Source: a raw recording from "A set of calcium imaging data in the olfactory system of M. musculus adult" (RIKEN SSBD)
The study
In vivo two-photon GCaMP imaging of the adult mouse olfactory system, from sensory neurons to mitral/tufted cells, comparing activity during nasal airflow (natural breathing, artificial sniffing or continuous flow) and during odors at several dilutions.

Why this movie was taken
One trial of a dilution series, not chosen for what it shows. Olfactory bulb mitral/tufted cells, probably dendrites in glomeruli (inferred); GCaMP variant not recorded. Odor: amyl acetate 1:100000; airflow: one artificial sniff per 0.6 s (both inferred). Both panels show the same 509 x 24 µm strip. Top: fluorescence (gray). Bottom: dF/F against the 41-46 s mean: black no change, red to yellow to white increase, blue to cyan decrease. 188 frames, 0.106 s apart, each the mean of 3 scans, from 41.0 to 60.8 s of a 315 s recording. Stimulus times are not recorded; the first of six odor presentations is inferred to start at about 48 s. No motion or bleaching correction; blurred, detector offset not subtracted, so shifts can mimic signal and dark areas are unreliable.

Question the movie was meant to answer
Does fluorescence in this strip change with the airflow or the odor, and if so where and when?

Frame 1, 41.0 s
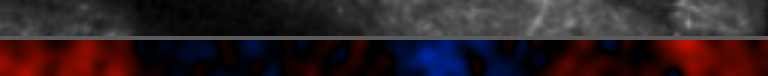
Mitral and tufted cells, the output neurons of the olfactory bulb, are at rest before odor here, but their calcium is probably not steady. Each sends an apical dendrite into a glomerulus, where axons of sensory neurons sharing one odorant receptor release glutamate onto it. Depolarization and spikes let calcium into the dendrite, and GCaMP brightens, lagging the electrical activity. Periglomerular and granule cells inhibit these dendrites, so calcium can also fall. In other work, sensory neurons respond to airflow pressure as well as odorants, so sniffing clean air alone can drive glomeruli rhythmically. The experiment asks how dilute amyl acetate, expected near 48 s, adds to that airflow drive.

GCaMP-rich neuropil, probably dendritic tufts of several glomeruli, lies on either side of a wide dim gap, which may be tissue between glomeruli or a vessel. Calcium signal is above its 41–46 s mean in the patch before the gap and in the farthest patch beyond it, but below it in the neuropil just across the gap. This frame belongs to that baseline, so these are fluctuations around it. Glomeruli at different sniff phases could produce the pattern; a small tissue shift could too, and one frame cannot separate them.

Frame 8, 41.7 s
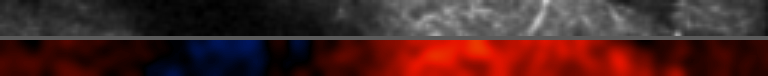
The tissue goes through about one rise-and-fall cycle in 0.6 s, matching the inferred sniff interval and well before odor, so airflow is probably pacing it. The neuropil before the gap falls from its high signal, recovers by about 41.5 s and is fading again by 41.7 s. The neuropil across the gap rises weakly near 41.2 s, drops at 41.4 s, then climbs to its strongest level yet, about 25% above its mean, at 41.7 s, lagging by roughly 0.1 s. If this is calcium, glomeruli are probably driven at different sniff phases, as different receptor inputs, local inhibition or different mixes of mitral and tufted cells could produce. In other work, many tufted cells and fewer mitral cells lock to sniffing without odor (PMC7378796).

Signal falls across nearly the whole strip between 41.2 and 41.3 s, and the thin bright process loses contrast by 41.4 s and regains it by 41.7 s. Tissue leaving focus could do this. However, a compact spot at the gap's edge keeps its contrast, and in the companion trial with continuous airflow the process stands out mainly during the odor response. It is therefore probably a GCaMP-filled dendrite whose own calcium can sharpen it.

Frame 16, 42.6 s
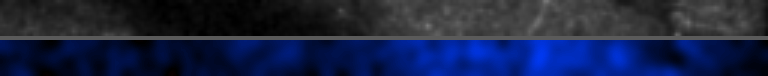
The neuropil repeats its cycle: the tissue beyond the gap peaks at 41.7 s and again, more weakly, at 42.3 s. That 0.6 s spacing matches the inferred sniff interval and strengthens the case for a rhythm locked to airflow before odor. The companion trial of this strip with continuous airflow has no such rhythm, so the sniff pulses are its likely source rather than breathing or heartbeat. If it is calcium, each sniff probably evokes a sensory volley that depolarizes mitral and tufted dendrites, with variable strength.

The lag survives. The neuropil before the gap and the farthest patch are already rising at 42.2 s, while the main neuropil is still near baseline. All three are high at 42.3 s, and the main neuropil then falls last, so it trails by a little under 0.1 s.

Pressure pulses could also push tissue through focus. The thin process weakens at 42.1 and 42.6 s and is clearer at 42.3 s, and signal falls across the strip between 42.3 and 42.5 s. The compact spot at the gap's edge keeps its contrast, which argues against defocus of the whole strip, though not against local tilt.

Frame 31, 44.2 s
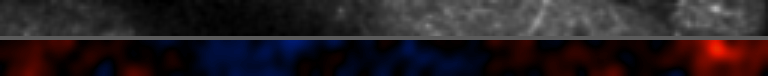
The mitral and tufted dendrites keep cycling at the sniff interval before odor, and the regions still move largely together with small lags. The main neuropil swings from well below its mean at 42.6 s to well above it at 42.9 s, is low again at 43.1–43.2 s and reaches its next high at 43.4–43.5 s, again about 0.6 s later. It falls with the whole strip at 43.8 s and recovers weakly by 44.1 s. The neuropil before the gap leads each rise, most plainly at 44.0 s, when the main neuropil is still below its mean. The thin process brightens more than its surroundings at 42.9 s, as a strongly driven dendrite or a refocused one could do.

The weak third high shows that cycle strength varies, as expected if sensory drive or inhibition changes from sniff to sniff.

A compact spot in the farthest patch brightens from 44.1 s to about 30% above its mean at 44.2 s, while the rest of that patch rises much less. Local calcium entry into one dendrite or cell, driven by the sniff or by spontaneous firing, is plausible. A bright structure slipping into focus could look the same, so recurrence at the same sniff phase is worth watching for.

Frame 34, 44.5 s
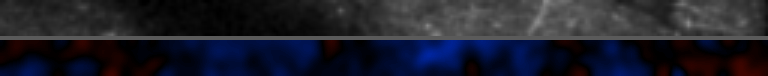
The mitral and tufted dendrites pass through the low phase of another sniff-length cycle, and the local event in the farthest patch looks like a brief calcium rise. From 44.2 to 44.4 s signal falls on both sides of the gap, deepest along the thin process, then returns toward its mean by 44.5 s. This low comes about 0.6 s after the one at 43.8–43.9 s, so sensory drive lapsing between sniffs would explain why separate glomeruli fall together. Shared inhibition or tissue leaving focus could add to it, but the compact spot at the gap's edge has kept its contrast through these lows.

The spot in the farthest patch follows its own course. It stays above its mean at 44.3 s while its surroundings drop below theirs, and is near its mean at 44.4–44.5 s. That graded loss, over about 0.2 s, is compatible with a few sniff-driven or spontaneous spikes in one dendrite or cell. A slight change of plane remains possible. Either way, it precedes the inferred odor onset.

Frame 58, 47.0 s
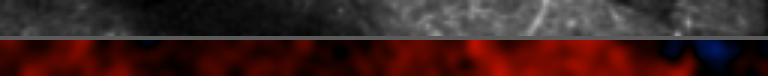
The mitral and tufted dendrites make one of their strongest pre-odor rises at 44.7 s: the main neuropil climbs about 20% and the farthest patch about 27% above its mean, one sniff interval after the last high. The compact spot in the farthest patch returns with it at 44.7–44.8 s, outlasting its surroundings as before. Recurrence at the same late sniff phase favours repeated calcium entry into one dendrite or cell, although a structure carried into focus by each pressure pulse could do the same.

The farthest patch then diverges. It falls with the rest of the strip at 45.6 s, but stays 10–20% below its mean through 46.1 s, while the other neuropil recovers and completes a cycle at 45.8–45.9 s. It skips that rise and rejoins at 46.5 s. Lower sensory drive or periglomerular inhibition could withhold a volley from one glomerulus, but slow local tilt or drift could too.

The main neuropil keeps the roughly 0.6 s rhythm, low at 46.2 s and high at 47.0 s, when the thin process is clear again. Through these cycles the spot at the gap's edge keeps its contrast, so strip-wide defocus is not needed. All of this precedes the inferred odor onset.

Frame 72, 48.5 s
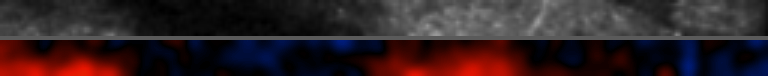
The farthest patch makes its largest rise so far, about 30% above its mean, at 48.3 s, close to the inferred odor onset, but it is not a convincing odor response. It falls at a time when the sniff rhythm was due to peak, the main neuropil's outer part rises modestly with it, and it is back near its mean by 48.5 s. In the companion trial with continuous airflow this patch makes similar brief rises before odor, so spontaneous or locally driven activity is plausible, as is a local shift of tissue. Before it, the patch had been mostly below its mean, touching it only near 47.6–47.7 s.

By 48.5 s the neuropil before the gap and the near part of the main neuropil are high instead, mainly along one edge of the strip, and the farthest patch does not join them. This comes about 0.2 s after the rhythm's expected high, when both regions were low in earlier cycles. An added sensory volley, perhaps the first odor reaching the nose, could explain that timing, although tissue sliding could also favour one edge. Odor drive should grow and recur over the next sniffs.

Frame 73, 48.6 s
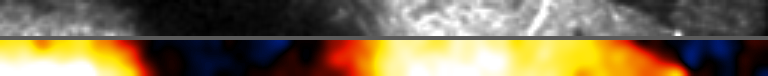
Mitral and tufted dendrites in the neuropil on both sides of the gap now fill with calcium almost together, and this is probably the first clear odor response. Between 48.5 and 48.6 s both regions brighten to more than double their mean, far beyond any earlier fluctuation, while the farthest patch stays near or slightly below its mean. The rise stops at an oblique border that follows the dark seam between the main neuropil and that patch, as expected if neighbouring glomeruli receive different receptor inputs. The companion trial with continuous airflow shows the same two responsive regions and the same silent patch, so the pattern belongs to the circuit rather than to one moment of tissue position. Refocusing cannot plausibly produce so large a change with such an edge.

An odor-laden sniff probably synchronizes many converging sensory axons, whose glutamate drives dendritic depolarization and spiking within about 0.1 s. The weaker rise at 48.5 s in the same regions was probably its beginning; the farthest patch's 48.3 s rise looks unrelated. Slow decay or recurrence with later sniffs would support this.

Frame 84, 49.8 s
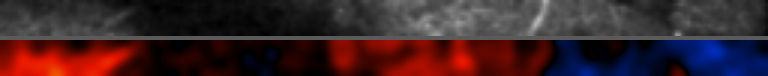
The mitral and tufted dendrites respond a second time, giving the recurrence expected if odor arrives sniff by sniff. Calcium peaks at 48.7–48.8 s on both sides of the gap, falls to about half or less by 49.1 s, is high again at 49.3–49.4 s, and by 49.8 s remains roughly 15–25% above its mean in the near main neuropil and before the gap. The 0.6 s between peaks fits one sensory volley per artificial sniff. The companion trial with continuous airflow, however, also shows two peaks about 0.6 s apart, so pulsed odor delivery or a rhythm within the circuit could set the spacing. The second peak is weaker before the gap and in the outer main neuropil, perhaps through adaptation or periglomerular inhibition; the near part reaches the display ceiling both times and cannot be ranked.

The same oblique border bounds both peaks. The farthest patch dips about 10% below its mean at 49.6–49.8 s, and dips similarly during the response in the companion trial, so inhibition from neighbouring active glomeruli is plausible.

The thin process stays bright while the neuropil around it dims at 49.1 s, so it is itself an odor-driven dendrite. Signal between the peaks falls by about a third to a half per 0.1 s, showing how quickly this sensor can report falling calcium here.

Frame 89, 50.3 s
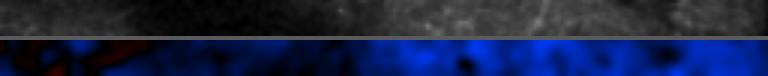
The mitral and tufted dendrites lose their remaining odor-related calcium, and no comparable third peak follows when the next sniff-locked volley would be expected, near 50.0 s. The main neuropil is close to its mean by 49.9 s, whereas the neuropil before the gap declines more gradually until 50.2–50.3 s, pausing at 49.8–49.9 s as if a weak third volley still reached it. Prolonged sensory drive, slower calcium clearance or weaker local inhibition could explain that difference. The odor may have ended, or adaptation may have weakened the volleys.

The later drop below baseline is probably the ordinary low of the sniff rhythm rather than inhibition left by the odor. From 50.1 to 50.3 s signal falls through the main neuropil and farthest patch to about 15% below the mean, the same depth and phase as the lows before odor, while the thin process loses contrast. The compact spot at the gap's edge keeps its contrast, so defocus of the whole strip is unlikely, though local tilt or weak added inhibition cannot be excluded. If this is only the rhythm, the dendrites should regain baseline signal within about 0.3 s.

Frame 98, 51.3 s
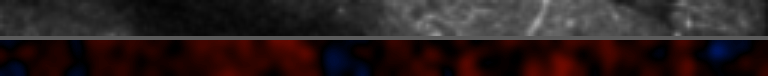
The mitral and tufted dendrites return to about baseline calcium and resume the sniff-length cycle, with no renewed odor response. The main neuropil recovers by 50.7–50.8 s, is low again by 51.0 s and regains its mean or slightly more by 51.3 s. These highs fall where the pre-odor rhythm, carried forward, predicts them, and the swings are about as large as before odor. The odor response therefore leaves neither a shift in timing nor lasting inhibition.

Both recoveries follow the same order. The farthest patch brightens first, at 50.5 s and 51.1–51.2 s, by about 16–18%, showing fine spots and fibres while the thin process is still faint, and the near part of the main neuropil recovers last. Glomeruli driven at slightly different sniff phases would produce such a sequence. Tissue tilting with each pressure pulse could too, and the change of fine structure keeps that possibility open. The farthest patch takes part in this rhythm although it did not respond to the odor, so its airflow drive, if neural, is separate from its odor sensitivity.

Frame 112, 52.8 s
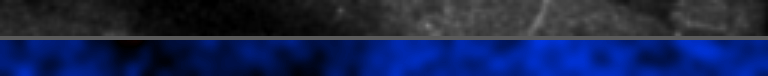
The mitral and tufted dendrites show no sustained return of the odor response; their signal keeps cycling around baseline, with highs near 51.3, 51.8–51.9 and 52.5 s. That spacing closely fits the 0.6 s sniff rhythm, so weak airflow-driven calcium probably persists.

At 51.8 s the neuropil before the gap brightens most and the main neuropil modestly, while the farthest patch stays low, roughly the grouping of the odor response. A weak sensory volley could do this, and it is gone by 52.0 s, as fast as signal fell between the odor peaks. At 52.5 s the thin process brightens more than the neuropil around it. Because this process also responded to odor, stronger calcium entry into that dendrite is as likely as refocusing.

The farthest patch stays below its mean from 51.5 s, even when the main neuropil rises, reaching it only barely near 52.4 s. Reduced sensory drive or local inhibition could do this, as could tilt. At 52.8 s signal falls across the strip, about 15% in the main neuropil, as the rhythm reaches its next low with the process still fairly distinct; a lapse between sniffs explains that without strip-wide movement.

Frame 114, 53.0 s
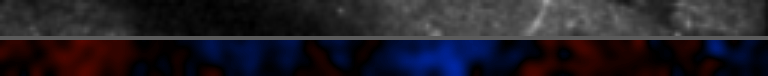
The mitral and tufted dendrites regain roughly baseline signal within 0.2 s, the rising half of another sniff-length cycle rather than a new odor response. The neuropil before the gap goes from below its mean at 52.8 s to near it at 52.9 s and modestly above it at 53.0 s. The main neuropil has so far recovered only around and beyond the thin process, while its near part is still low, so the border seen in the odor response is not reproduced.

This order, neuropil before the gap first and near main neuropil last, repeats the small lags of earlier cycles and fits glomeruli, or groups of dendrites, driven at different sniff phases. The rise begins about 0.6 s after the previous one, so each sniff may be sending a weak sensory volley.

Fine structure also changes: the thin process brightens as a fibre in the farthest patch fades, and small spots in the near neuropil are replaced. Different dendrites filling with calcium at different phases could do this. A slightly tilted or different plane, paced by airflow pressure, could as well.

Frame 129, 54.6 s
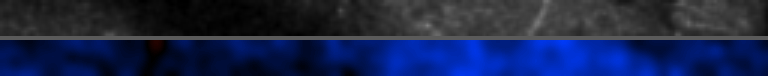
The mitral and tufted dendrites show no new odor-sized calcium response, only the sniff-length alternation around baseline. The main neuropil is slightly high at 53.1 s, low at 53.3–53.5 s, slightly high at 53.7 s, low at 53.9–54.0 s, high at 54.2–54.4 s and clearly low by 54.6 s. The 0.6 s between highs matches the inferred sniff interval, so airflow is probably driving weak sensory volleys or paced tissue movement.

Both later highs bring a clear thin process and much the same fine spots in the near neuropil, while the process is weaker at 54.0 s. Structure that returns at the same sniff phase could mean the same dendrites being driven again, or one plane revisited. At 53.5–53.6 s the farthest patch and the neuropil before the gap rise ahead of the main neuropil.

At 54.1–54.4 s the grouping resembles the odor response. The neuropil before the gap rises first, by about its usual 6%, and the main neuropil follows by 0.1–0.2 s, while the farthest patch stays below its mean beyond the seam. A weak volley to the responsive glomeruli is the better reading. These returns above the mean argue against lasting inhibition after the odor.

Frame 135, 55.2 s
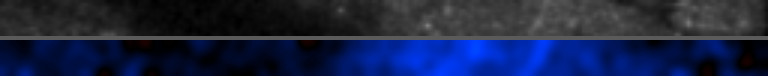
The mitral and tufted dendrites go through another roughly 0.6 s cycle around baseline, and its high is probably a weak airflow-driven volley, though far smaller than the odor response. The neuropil before the gap rises first, at 54.7 s, while the main neuropil is still low. It and the outer main neuropil are modestly high at 54.8–54.9 s, and the farthest patch stays below its mean beyond the seam. This partly repeats the odor grouping, as shared sensory drive to the responsive glomeruli could do. The near part of the main neuropil only reaches about its mean, however, so the match is incomplete.

The low at 55.1–55.2 s is deepest in the main neuropil, about 20% below its mean and strongest along the thin process, which fades with it. Falling calcium in a dendrite that this airflow also drives would do that, as would local defocus. The farthest patch again recovers first, regaining fine spots by 55.2 s, so it either leads in sniff phase or sits at a different depth. Airflow could pace both weak calcium entry and tissue movement.

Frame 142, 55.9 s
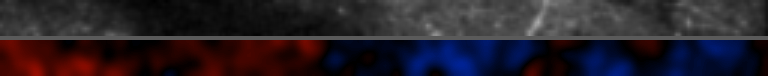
The mitral and tufted dendrites complete one small cycle and start the next, with no odor-sized response. After the low at 55.2 s, the neuropil before the gap and the main neuropil beyond the thin process reach a modest high at 55.4 s; the main neuropil's near part follows, only touching its mean at 55.5 s. Signal then falls across the strip, lowest at 55.7 s with the process faint. The compact spot at the gap's edge keeps its contrast there, so this is more likely the ordinary low between sniffs, perhaps with local tilt, than the whole strip leaving focus.

The recovery is staggered. The neuropil before the gap regains its mean by 55.8 s and is about 9% high at 55.9 s, when the main neuropil is still partly low. That is the lag of just under 0.1 s seen in earlier cycles, so a weak airflow-driven volley reaching this glomerulus first is plausible. The rise also extends through much of the dim gap, where dF/F is unreliable, so out-of-focus light or a small tissue shift may contribute. The farthest patch leads less clearly this time, so any fixed tilt of the tissue is less secure.

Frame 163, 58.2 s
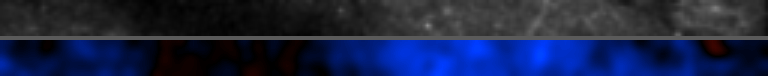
The mitral and tufted dendrites show no second odor response; they pass through four cycles at the sniff interval, with highs near 56.1, 56.7, 57.3 and 57.9 s. Airflow is therefore still pacing them. At 56.2, 57.4 and 58.2 s, as signal falls from a high, the same compact spot appears in the farthest patch and another in the near neuropil. Around the highs other fibres and spots replace them. An exchange that follows the sniff phase could be different dendrites filling with calcium at different times, or tissue moved between two depths by each pressure pulse.

The 56.6–56.7 s rise is the largest since the odor response in the outer main neuropil, at about 20%. It spreads within 0.1 s to the farthest patch, across the seam, with crisp fibres, so it is not the odor grouping. Broad airflow drive or local refocusing fits better. At 57.7 s the neuropil before the gap is high while the near part of the main neuropil is still low, the usual lag.

By 58.2 s the main neuropil falls about 20% as the thin process nearly fades, while the farthest patch stays near its mean. Lapsing sensory drive, local inhibition or uneven defocus could cause this; signal should return with the next sniff.

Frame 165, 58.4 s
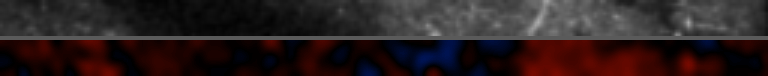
The mitral and tufted dendrites regain about baseline signal within 0.2 s, on time for the next sniff, so the deep fall at 58.2 s was probably the low of the airflow rhythm rather than lasting inhibition. The main neuropil recovers as the thin process brightens again. Defocus and refocus would look alike here, but the compact spot at the gap's edge holds its contrast, so the whole strip has not moved in depth. Fine structure switches too: the compact spots in the farthest patch and near neuropil fade by 58.3 s, and short fibres appear close by, as dendrites active at different sniff phases or a local change of depth could produce.

The farthest patch leads again, slightly above its mean at 58.3 s while the main neuropil is still low. By 58.4 s the neuropil before the gap and the main neuropil from the process outward are modestly high, and the near part only reaches about its mean. Signal is still climbing about 0.5 s after the last high, as a weak airflow-driven volley would be at this point of the cycle. It lacks the size and grouping of the odor response.

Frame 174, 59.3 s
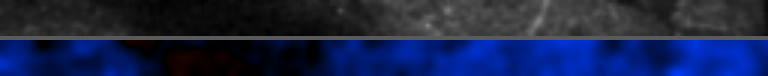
The mitral and tufted dendrites make their strongest rise since the odor response at 58.5 s: the main neuropil brightens about 20% on both sides of the thin process and along it, while the farthest patch stays slightly below its mean beyond the seam. That boundary matches the odor response, so a stronger airflow-driven volley into the main neuropil's glomerulus is a good reading. The neuropil before the gap adds only its usual 5%, so the match is partial. The near part keeps the signal longest, at 58.6 s, and the rise is gone by 58.7 s, leaving one compact spot.

The next cycle, about 0.6 s later, is differently distributed. The farthest patch recovers first at 58.8 s and is about 19% high at 58.9 s. By 59.0 s signal is high on both sides of the seam, with crisp fibres in the outer main neuropil and farthest patch, and by 59.2 s the farthest patch falls most. This order, farthest patch first and near part last, fits glomeruli driven at different sniff phases, or unevenly deep tissue sweeping through focus. By 59.3 s all are about 15% low, the usual depth of the rhythm's low.

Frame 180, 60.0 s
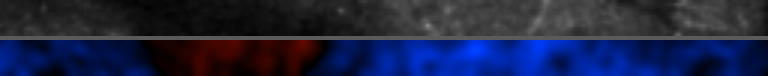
The mitral and tufted dendrites complete another cycle of about 0.6 s around baseline, with highs near 59.0–59.1 and 59.6 s, but show nothing resembling the odor response. The main neuropil regains its mean or slightly more by 59.6 s, just as the thin process becomes brightest, and is deeply low by 60.0 s as the process fades. The process and neuropil may share one sniff-driven calcium rhythm, so their changing together does not by itself show defocus; the compact spot at the gap's edge keeps its contrast.

The farthest patch leads, reaching its mean at 59.4 s and its high, about 15%, at 59.5–59.6 s along a crisp oblique fibre, while the near part of the main neuropil lags and barely reaches its mean. The rise crosses the seam that bounded the odor response. Airflow reaching many glomeruli regardless of odor tuning would do that, with the farthest patch driven slightly earlier; unevenly deep tissue moved by each pressure pulse is the main alternative. At 60.0 s the farthest patch is already less low than the main neuropil, probably starting the next cycle.

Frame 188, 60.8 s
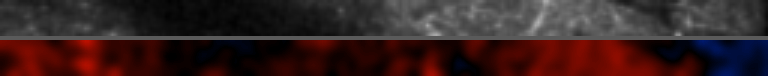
The mitral and tufted dendrites finish one small cycle, peaking near 60.2–60.3 s, and are near the top of another at 60.8 s, without another odor-sized response. In the first, the neuropil before the gap leads and at 60.2 s reaches about 15% above its mean, its highest since the odor response. The main neuropil follows by 60.3 s as the thin process brightens, and the farthest patch hardly rises after 60.1 s. A weak airflow-driven volley to the glomeruli that answered the odor fits this grouping. The near part keeps its signal longest, around a compact spot at 60.4 s, and the strip is low by 60.5–60.6 s.

The second cycle repeats it: the neuropil before the gap leads at 60.7 s, the main neuropil follows, and the farthest patch stays slightly low. The lag before the main neuropil is the steady feature, whereas the farthest patch joins some sniffs and not others.

The 48.5–50 s rise remains the only convincing odor response here: large, bounded by the seam and repeated once. Its cause remains inferred without stimulus times. The smaller rhythm is paced by the sniffs; it is probably calcium at least in part, though local movement cannot be fully excluded.

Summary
Sensory axons sharing one odorant receptor converge on a glomerulus and release glutamate onto mitral and tufted dendrites. Depolarization and spiking let calcium in, which GCaMP reports, while local interneurons can restrain it. Signal in these dendrites cycled around its mean every 0.60 s, the inferred sniff interval, with the same size (about 8–15% each way) and timing before and after the odor. The neuropil before the gap led the near main neuropil by about 0.08 s. The companion trial with continuous airflow lacks this rhythm.

At 48.5–48.6 s, neuropil on both sides of the dim gap brightened to more than double its mean, while the farthest patch, beyond an oblique seam, stayed near its mean. Signal fell partway by 49.1 s, peaked again at 49.3–49.4 s and declined by about 50.3 s. This is probably one or more glomeruli driven by two odor-laden sniffs. Afterwards only the small sniff-length cycles remained, with no lasting inhibition evident.

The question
Fluorescence very probably changes with odor: the rise at 48.5–48.6 s and its repeat at 49.3–49.4 s are large, occupy the neuropil on both sides of the gap and stop at the seam. The continuous-airflow trial reproduces that footprint, about 0.7 s later and smaller. The timing fits the inferred onset near 48 s, but no stimulus times confirm it.

Fluorescence also changes with periodic airflow, across all the neuropil and throughout the movie. Calcium is the likelier cause. A compact spot at the gap's edge, whose own contrast does not rise with odor, keeps its contrast through the cycles, whereas blur strong enough to fade the thin process would have cut it by more than half. The process itself responds to odor, so its sharpening need not mean refocusing, and signal between the odor peaks falls as fast as in the small cycles. In other work, many tufted and some mitral cells lock to sniffing without odor (PMC7378796). Local tilt from pressure pulses is not excluded, because fine structure changes with sniff phase and the continuous trial removes that movement too.

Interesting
1. The farthest patch joins many airflow cycles yet ignores the odor that drives its neighbour (48.6, 49.3 s). Airflow sensitivity and amyl acetate sensitivity may therefore differ between glomeruli. I am confident of the odor boundary, seen in two trials, less of its anatomy. Mapping glomerular outlines and testing higher concentrations would show whether this patch is insensitive, has a higher threshold or is inhibited, as its small dip at 49.6–49.8 s hints.

2. The steady lag between regions suggests that glomeruli are driven at different sniff phases, which could carry timing information. Confidence is moderate for calcium. A calcium-independent reference fluorophore, and blocking sensory input while keeping the airflow, would separate neural phase from movement.

3. The large response lasts only two peaks, 0.6 s apart. The continuous-airflow trial shows the same number and spacing, so sniffing alone may not set them; pulsed odor or circuit dynamics could. The odor may have ended, or adaptation or presynaptic inhibition may have curtailed it. Recording odor and airflow timing and varying odor duration would separate these.

